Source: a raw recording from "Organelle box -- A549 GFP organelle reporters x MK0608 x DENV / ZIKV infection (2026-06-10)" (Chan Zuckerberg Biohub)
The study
Live A549 human lung adenocarcinoma cells carrying one GFP organelle marker and one mCherry virus reporter are filmed with or without dengue or Zika virus, and with MK-0608 (an inhibitor of viral genome replication) or its solvent DMSO.

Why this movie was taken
It is one of 16 fields of the Zika virus plus DMSO condition; uninfected and MK-0608 wells are the comparisons. Fields of one well may overlap and are not independent replicates. Top left: GFP-SEC61B (endoplasmic reticulum). Top right: label-free phase, one plane. Bottom left: mCherry pAL17, a Zika translocation sensor; from general knowledge, not the record, such sensors are anchored in the endoplasmic reticulum and move to the nucleus when cut by the viral protease. Bottom right: merge, GFP green, mCherry magenta. Spinning-disk confocal, 0.352 µm per pixel. Four frames, at 0, 6, 12 and 18 h after the first; filming began a few hours after virus was added (exact delay and dose not given). GFP is a maximum projection that may not span the whole cell depth. Gamma is 0.7, contrast is fixed, and the brightest parts can saturate. There is no bleaching, drift or focus correction; cells can move, divide or detach unseen between frames.

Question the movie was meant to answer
In Zika-exposed cells without drug, do the distribution of the sensor and the appearance of the endoplasmic reticulum marker change over 18 h, and if so when and in which cells?

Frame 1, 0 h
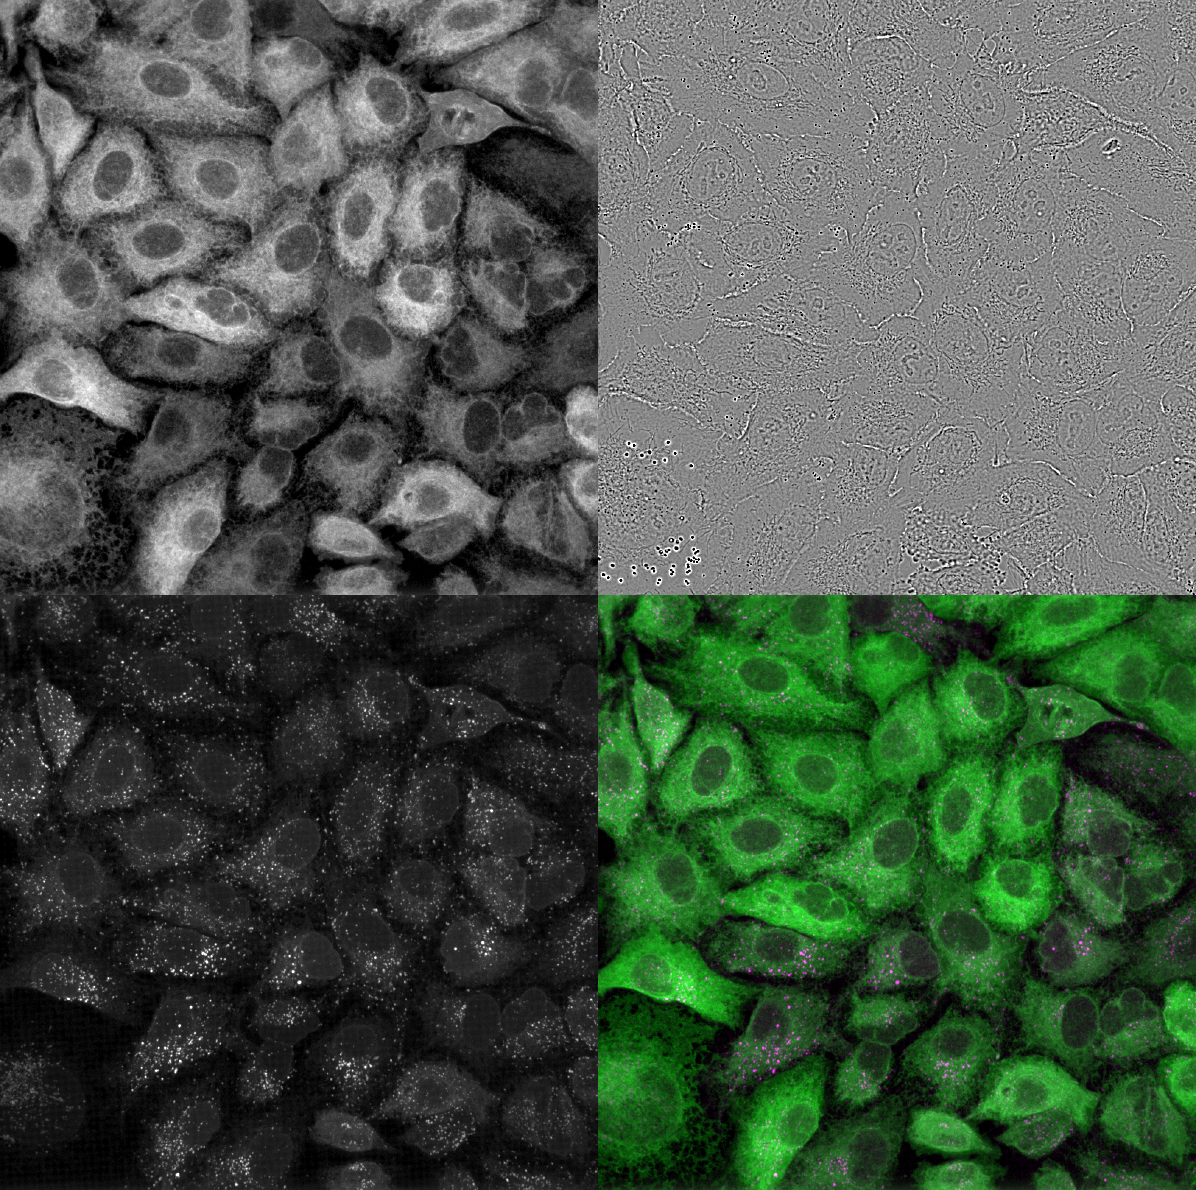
These A549 cells form a nearly confluent epithelial sheet, and each one's endoplasmic reticulum (ER) is the membrane Zika virus would use. SEC61B, part of the channel that passes new proteins into the ER, marks a network continuous with the nuclear envelope: fine rims around dark nuclei, dense membrane nearby and a looser mesh at the periphery. In other work, Zika translates its polyprotein at the ER, cuts it with the NS2B-NS3 protease and remodels these membranes into replication compartments. The sensor should report that protease by releasing mCherry into the nucleus, so the film asks whether sensor relocation and ER rearrangement appear, and in the same cells.

For now, the cells show no clear sign of advanced infection. Diffuse sensor is dim and about as strong over most nuclei as over the nearby cytoplasm, and uninfected wells have the same baseline, so a faintly visible nucleus does not report cleavage. The many bright puncta are probably mCherry accumulating in lysosomes, since it resists degradation there, though sensor aggregates are possible. The ER has no obvious dense mass beside nuclei; differing SEC61B brightness probably reflects expression and cell thickness. Several cells toward the right already have lobed nuclei, and one compact upper-right cell appears to be in mitosis, with both markers excluded from what are probably condensed chromosomes. Virus may already have entered, but protease activity could still be below detection.

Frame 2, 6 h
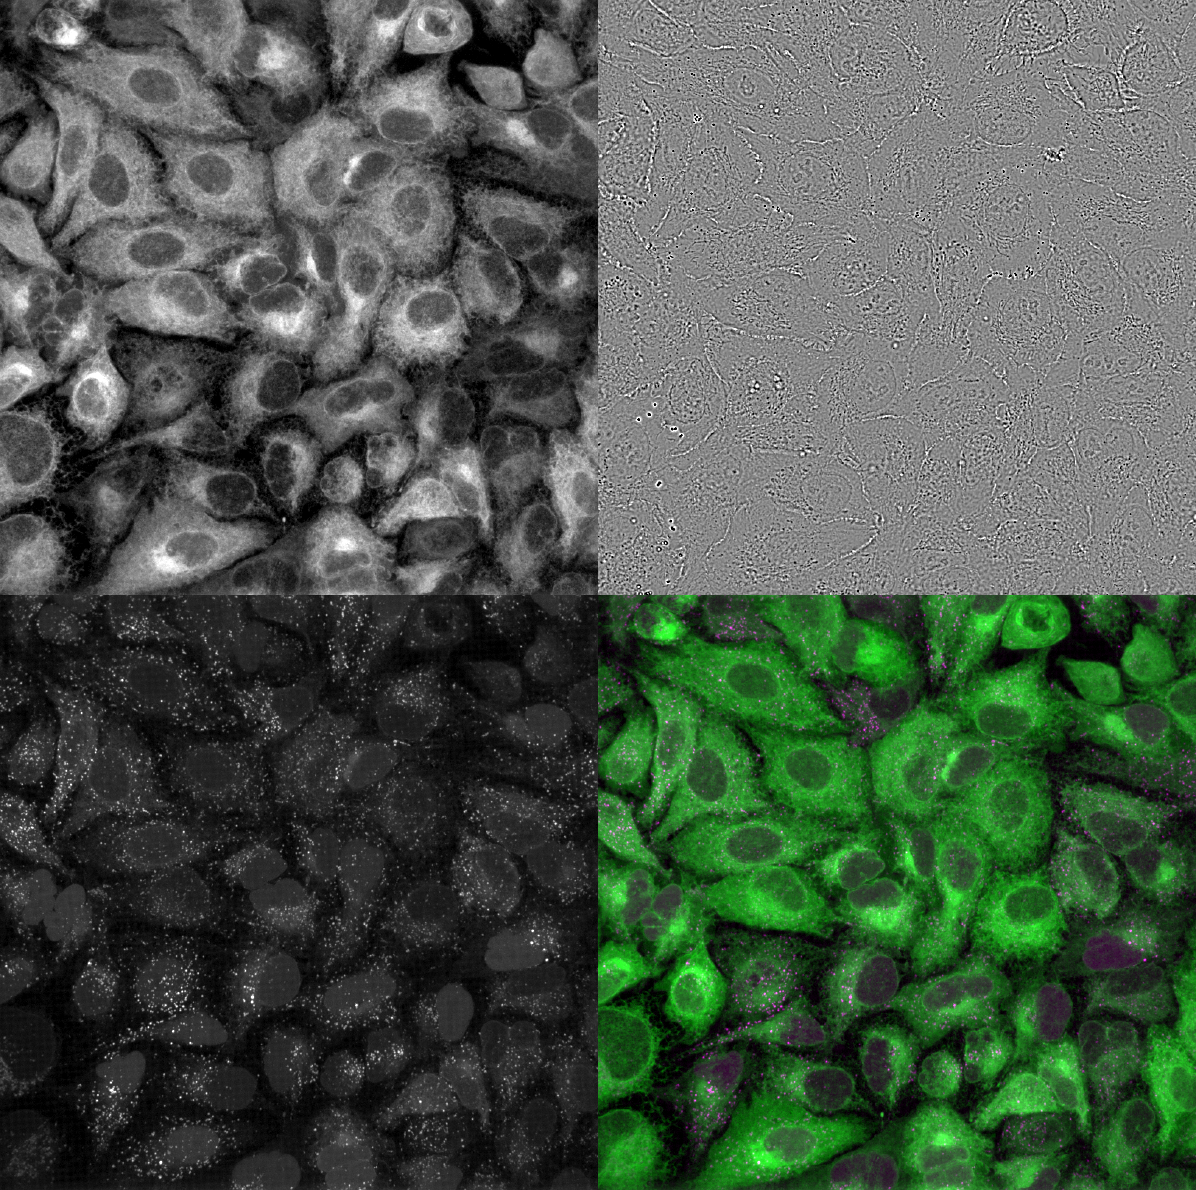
Viral protease is probably now active in a subset of cells, and their ER is being reorganised. Diffuse sensor fills many nuclei above the surrounding cytoplasm, most strongly in the lower half and at the right and left edges, as expected if NS2B-NS3 has cut the reporter free. Neighbours in the upper left keep dim nuclei and an evenly spread ER, so the response differs from cell to cell.

SEC61B membrane has gathered into a dense patch on one side of the nucleus in several cells, often against a flattened or indented nuclear face. In the central pair and the left-hand cluster, this accompanies nuclear sensor, which fits Zika building replication membranes. The match is incomplete: some strongly positive nuclei lie in cells with dim SEC61B and no clear patch. Six hours between frames hides which change came first. Puncta persist, so that mCherry pool probably does not report cleavage. Most cells remain spread.

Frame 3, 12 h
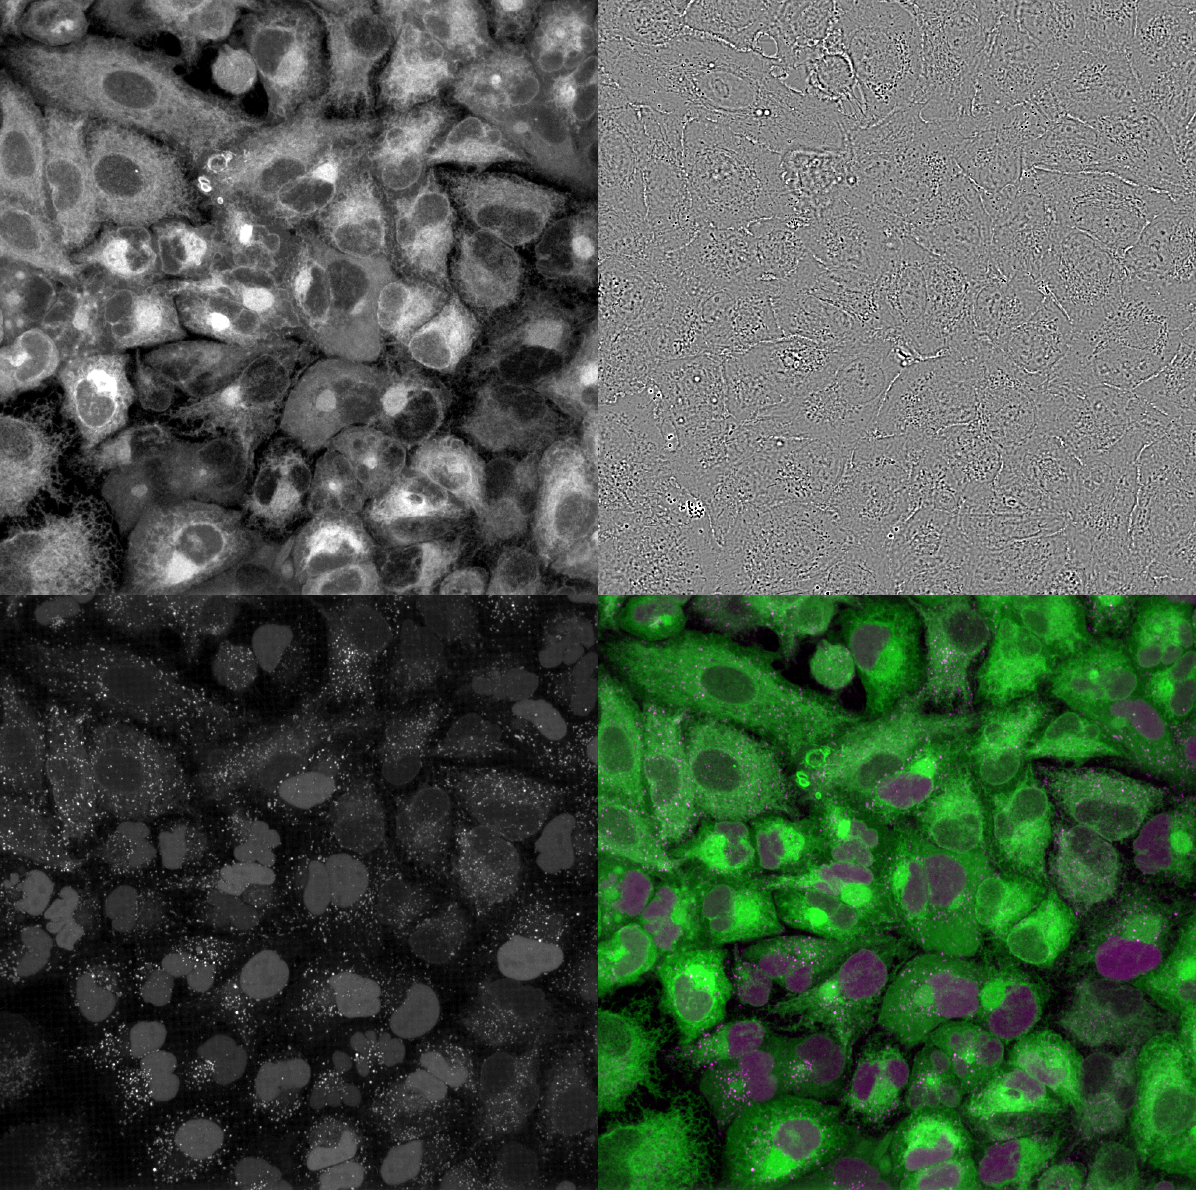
Zika infection is probably now advanced in much of the sheet: viral protease has released sensor into more nuclei, and more brightly, with clearly positive nuclei rising from about 6 to 21, while the ER has condensed further. SEC61B patches have become compact, often rounded masses beside or pressed into nuclei, many of which are indented, lobed or split into several profiles. In other work, Zika gathers ER into a compact compartment beside the nucleus, held in a microtubule cage, and the adjoining nucleus becomes bean-shaped (PMC8699624), so the mass could be deforming it here. Lobing alone is weak evidence, because some right-hand cells had it at 0 h and uninfected cells in this experiment show it too; earlier failed division is another possibility.

The two responses now coincide more often. The strongly positive cell near the right edge had only a faint ER patch at 6 h; its nucleus is now nearly twice as bright beside a distinct ER mass. Still, a central-right pair has dense ER but little nuclear sensor, so neither sign alone identifies every responding cell. Upper-left cells keep dim nuclei and spread ER, perhaps uninfected or at an earlier stage. Ring-shaped SEC61B fragments within granular material at the border of that quiet group suggest one cell died, though its death was not captured.

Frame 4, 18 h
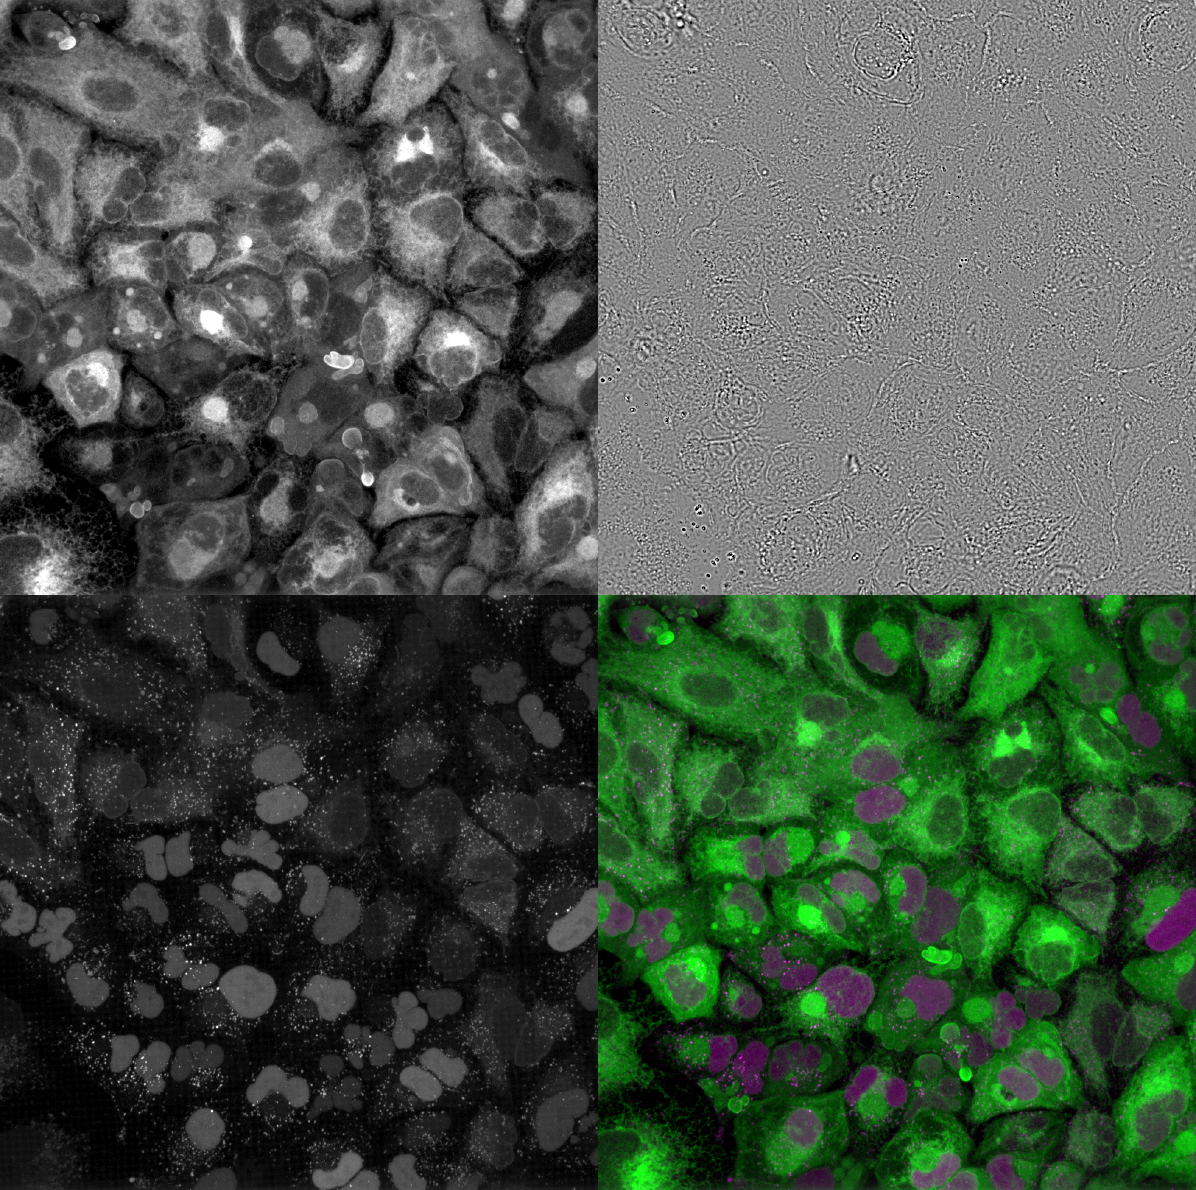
Infection now seems to be consolidating more than spreading. Released sensor is still building up in many nuclei: the right-edge nucleus is about a quarter brighter than at 12 h, while diffuse sensor across the rest of the sheet has dimmed. That points to continued cleavage and import rather than sensor merely persisting, as with a similar reporter whose nuclear signal kept rising through dengue infection (PMC9640912). Clearly positive nuclei increase only from about 21 to 26. Likely recruits include a cell near the top and one at the lower right, each with sensor newly filling the nucleus beside a denser ER patch, and more weakly a cell at the edge of the quieter upper-left group; the elongated cell above that one still has spread ER and a dim nucleus.

The ER masses often have rounder, sharper edges, and one left-central cell carries several smaller SEC61B globules around its main mass. These are probably remodelled membranes; SEC61B overexpression alone is a weaker explanation, since uninfected cells with the same marker have bright ER but lack such compact masses. A cell in the upper right and the large flat lower-left cell have bright perinuclear ER but little nuclear sensor, so the two signs remain only partly linked.

New SEC61B-rimmed blebs among the central and lower cells, and near both upper corners, suggest local injury or death, but most of the sheet stays attached. Two uninfected fields have almost no positive nuclei by 18 h, and two MK-0608 fields have about half as many as here, most of them appearing only after 12 h. Much of the response therefore appears to need virus, and its early onset to need genome replication.

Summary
These A549 cells carry two readouts of Zika's use of the ER: SEC61B shows the membrane, and the mCherry sensor should enter the nucleus after viral protease cuts it from its ER anchor. At 0 h, the ER was mostly a spread network and sensor was diffuse and punctate, without clear nuclear enrichment. By 6 h, a subset of cells had moderately positive nuclei, and several had ER gathered on one side of the nucleus. By 12 h, nuclear sensor was brighter and more widespread, ER masses were compact, and many nuclei were indented or split into lobes. This fits viral polyprotein processing alongside construction of replication membranes; in other work, dense perinuclear SEC61B membrane in Zika-infected cells overlaps viral double-stranded RNA (PMC7708840), though neither virus nor its RNA was imaged here. At 18 h, nuclear sensor was brighter still while diffuse sensor elsewhere dimmed, ER masses were often rounder, and fewer cells had newly joined. SEC61B-rimmed fragments at 12 and 18 h suggest limited injury or death. Most of the sheet remained attached, and several upper-left cells stayed quiet.

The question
Largely yes. Both markers change: clearly positive nuclei numbered about 0, 6, 21 and 26 at 0, 6, 12 and 18 h, and perinuclear ER condensation followed a similar course, especially in left-central, central and lower cells. They often coincide, but some cells show dense ER with little nuclear sensor and, at 6 h, some show the reverse. Six-hour gaps prevent reliable tracking of many cells and hide which change comes first. The comparison fields support Zika as the cause. Two uninfected fields had at most one positive nucleus at any time and no comparable compact ER masses, although some cells had bright perinuclear ER. Two fields of Zika with MK-0608 had 0 to 3 positive nuclei through 12 h, then 11 and 13 at 18 h, with some dense ER patches, so the drug seems to delay the response rather than abolish it. Another field of the same untreated Zika well behaved like this one. Each condition was checked in one well only, so independent wells are still needed.

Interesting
1. Many sensor-positive cells have lobed or multiple nuclear profiles by 12 h. In other work the nucleus becomes bean-shaped beside the Zika ER compartment (PMC8699624), so ER masses may deform nuclei. But lobed nuclei also occur in the uninfected wells and were present here in some right-hand cells at 0 h, so earlier failed division or this cell line's habit may contribute. Indentation beside a mass is fairly clear, the cause of full lobing uncertain. Frequent imaging with DNA and membrane labels, scored against uninfected cells, could distinguish these.

2. Compact SEC61B masses at 12 and 18 h carry only weak sensor, often modestly above nearby cytoplasm but below the bright nuclei. Local cleavage may leave little anchored sensor there, or the masses may be replication membranes packed in an aggresome-like cluster, as reported in Zika-infected A549 cells (PMC13288479). Moderately sure of the pattern, unsure why, because puncta and neighbouring nuclei contaminate the signal; a cleavage-resistant sensor, NS3 and double-stranded RNA staining, and electron microscopy would test it.

3. Responding cells form neighbourhoods from 6 h, while the upper left stays mostly quiet. Local spread, uneven inoculum or related cells sharing susceptibility could explain this. Low confidence from one field; spatial statistics across independent wells, viral staining and neutralising antibody added after entry would help separate these.

